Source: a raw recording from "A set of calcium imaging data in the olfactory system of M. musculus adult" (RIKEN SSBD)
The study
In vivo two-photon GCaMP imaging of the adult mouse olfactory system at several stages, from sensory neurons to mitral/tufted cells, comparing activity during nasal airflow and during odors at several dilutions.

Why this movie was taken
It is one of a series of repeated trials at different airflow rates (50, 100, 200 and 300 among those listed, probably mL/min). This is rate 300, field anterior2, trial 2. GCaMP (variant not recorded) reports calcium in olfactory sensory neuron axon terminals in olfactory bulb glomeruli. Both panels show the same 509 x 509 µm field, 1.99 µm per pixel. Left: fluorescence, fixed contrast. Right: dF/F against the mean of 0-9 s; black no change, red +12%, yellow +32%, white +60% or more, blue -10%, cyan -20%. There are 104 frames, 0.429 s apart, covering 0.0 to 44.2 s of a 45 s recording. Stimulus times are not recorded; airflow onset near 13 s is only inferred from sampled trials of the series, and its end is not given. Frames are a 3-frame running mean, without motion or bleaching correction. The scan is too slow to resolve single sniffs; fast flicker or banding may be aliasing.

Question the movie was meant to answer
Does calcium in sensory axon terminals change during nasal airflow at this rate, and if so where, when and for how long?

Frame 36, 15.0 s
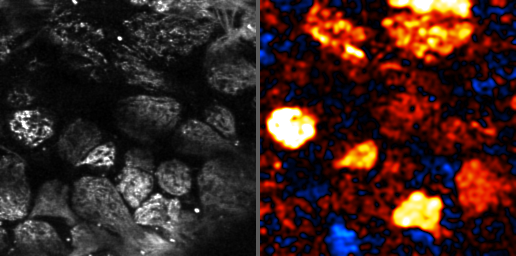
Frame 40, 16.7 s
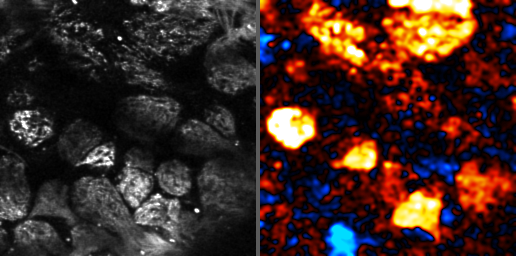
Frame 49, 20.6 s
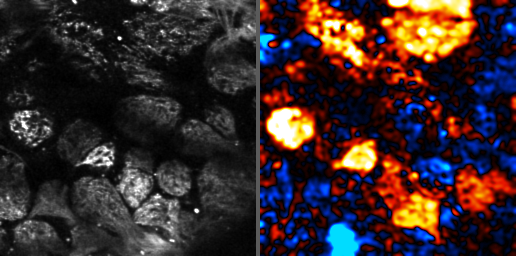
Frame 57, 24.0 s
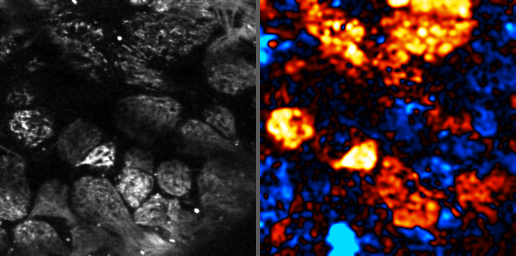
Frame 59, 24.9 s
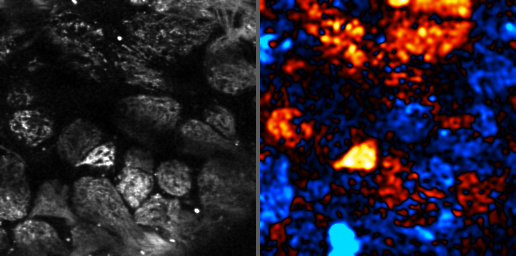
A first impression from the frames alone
One glomerulus loses calcium signal during airflow and recovers over seconds. Frames: the signal falls from about 14-15 s, lies below the -20% display floor through much of airflow, starts back near 25.7 s and is close to baseline by about 32 s, with its weave in view. Other glomeruli rise at the same time. Knowledge: resting terminal calcium depends on tonic firing, and presynaptic inhibition lowers calcium entry. Inference: airflow, or an odor it carries, may silence tonically active neurons of one receptor type, or interglomerular inhibition may act on it. A drop this large implies substantial resting calcium entry. The summary says the dip recurs in every other trial examined.

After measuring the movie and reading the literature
Airflow dims one glomerulus while others light up
When air is blown through a mouse's nose, one small cluster of smell-nerve endings loses roughly a fifth to a half of its resting glow and takes several seconds to recover, in all six recordings checked of one field, while other clusters brighten; the cause was not tested.

First, what could not be tested: there is no calcium-insensitive marker, cell-body recording, drug, zero-flow trial or breathing trace, so the mechanism is open.

Most responsive glomeruli in this field brighten when air flows through the nose. One at the lower edge dims, in 6 of 6 movies of one field. In the main movie it loses 47% by 20-24 s on the left panel, against a baseline SD of 1.8%, and is within 2% of baseline by 40 s. The panel exaggerates depth about 1.3-1.45-fold, so about 35% is the figure on the dF/F panel's scale. A 3-frame running mean smears timing by under a second and cannot create a ten-second dip. Single-plane imaging without motion correction could contribute.

It is probably calcium at least in part. The change is confined mainly to the glomerulus, with a sharp right border, drift stays below half a pixel, and the weave returns. Against this, a bright spot on the left border falls 22-32% at rates 200-300 and tracks the dip across movies (r 0.94, n=6). Dividing by it leaves a 16-31% dip in 6 of 6, but without flow grading. The spot may be an axonal process of the same glomerulus or a sign of an optical change; at rate 50 it falls only 5% while the glomerulus falls 24%. A strip to the right falls slightly as well.

Raw dips are 24% at rate 50, 28% at 100, 34% at 200 and 37-50% at 300, with one movie each at the lower rates. They follow excitation of other glomeruli in perfect rank order (n=6), which suits lateral inhibition or a shared flow drive. Yet a dip of 24-28% remains where excitation averages only 7-9%. Recovery is slow: half-recovery 27.0-28.3 s in 5 of 6 movies, when the upper-left responder is at half by 24.0-24.5 s; 50_2 reverses this and overshoots. Inference: a tonic drive to these axons is removed and slowly restored. I favour a cause in the nose over bulb inhibition only slightly, about 45 to 35%.

The first reader's observation is confirmed; its two mechanisms both survive undecided. The record reports no result and the presumed paper was unreadable. The nearest opened work reports mild airflow-linked suppression averaged over dorsal glomeruli (PMC6768483); inhibitory odor responses in sensory axons are also known (PMC7335155). What remains new is one strong, repeatable example in one field.

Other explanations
1. Presynaptic inhibition of the terminals (GABA-B/D2) from other glomeruli or centrifugal input, about 35%. For: rank order of dip and excitation, n=6; delayed onset would also fit a circuit effect; presynaptic inhibition lowers terminal calcium (cited in PMC7335155). Against: a sizeable dip with little visible excitation at 50 and 100; nearby triangular, rod and bottom-left glomeruli stay within about 5% in the main movie; PMC7335155 says GABA-B reduction is largely intraglomerular. Unseen glomeruli may be active.

2. Local optical or focus change (overlying vessel, absorption, small axial shift) as the main cause, about 15%; as a contributor, more likely. For: border spot falls with a similar time course and r 0.94 across movies; right-hand strip falls too. Against: in 50_2 spot -5%, glomerulus -24%; after dividing by the spot 16-31% remains in 6 of 6; isolated puncta elsewhere have median change between -4.5% and +7%. Pixel slope below ratio argues against pure absorption, but defocus or blur could also give it. The spot may itself be a GCaMP-filled process.

3. Bleaching, whole-field drift, saturation or clipping as the sole cause, below 2%. Display black level does exaggerate depth, not existence: the dF/F panel shows it too.

4. pH or indicator effects, about 3%: untested.

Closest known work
Nearest opened: PMC6768483 (passages). Same: glomerular responses to clean airflow and vacuum; dorsal bulb shows 'mild response suppression' with pressure changes, and most lateral-bulb glomeruli fall below the breathing response in clean air. Differs: averaged over many glomeruli in z-scores. Left as new: one glomerulus with a large, repeatable fall and slow recovery.

PMC7335155 (passages): inhibitory responses noted in sensory axon glomeruli and, less easily, in cell bodies; odors, not airflow.

PMC13116878 (passages): tonic glomerular activity depends partly on airflow and could support graded decreases. Nostril plugging lowered it, the opposite sign; clean air had no group effect though some glomeruli moved slightly up or down.

PMC8578712 (passages): mitral/tufted suppression persists under a GABA-B blocker; postsynaptic, indirect.

PMC5676773 (not opened, abstract): Drosophila odors reduce constitutive receptor activity and basal firing.

Inagaki et al. 2020 (not opened, cited in PMC7335155): title reports widespread inhibition in mouse sensory neurons in vivo; not found in the open collection.

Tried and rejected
Whole-field drift, saturation and bleaching as sole causes: rejected. Optical shadow or focus: tested by regression, edge profile, puncta and spot normalisation; weakened, not eliminated. The two brightest distant spots are saturated and are poor controls. Dissociation of the dip from excitation: tested and came out mixed, with perfect rank correlation but a dip not proportional to excitation. Flow grading: present in raw dips, lost after dividing by the border spot. A left-edge patch (y 47, x 5) falls 15-36% in 6 of 6 movies but is cut by the edge near vessel-like structures; not claimed. 300_4 and 100_1 not opened (limit of five). Presumed source and Inagaki 2020 not returned by search.

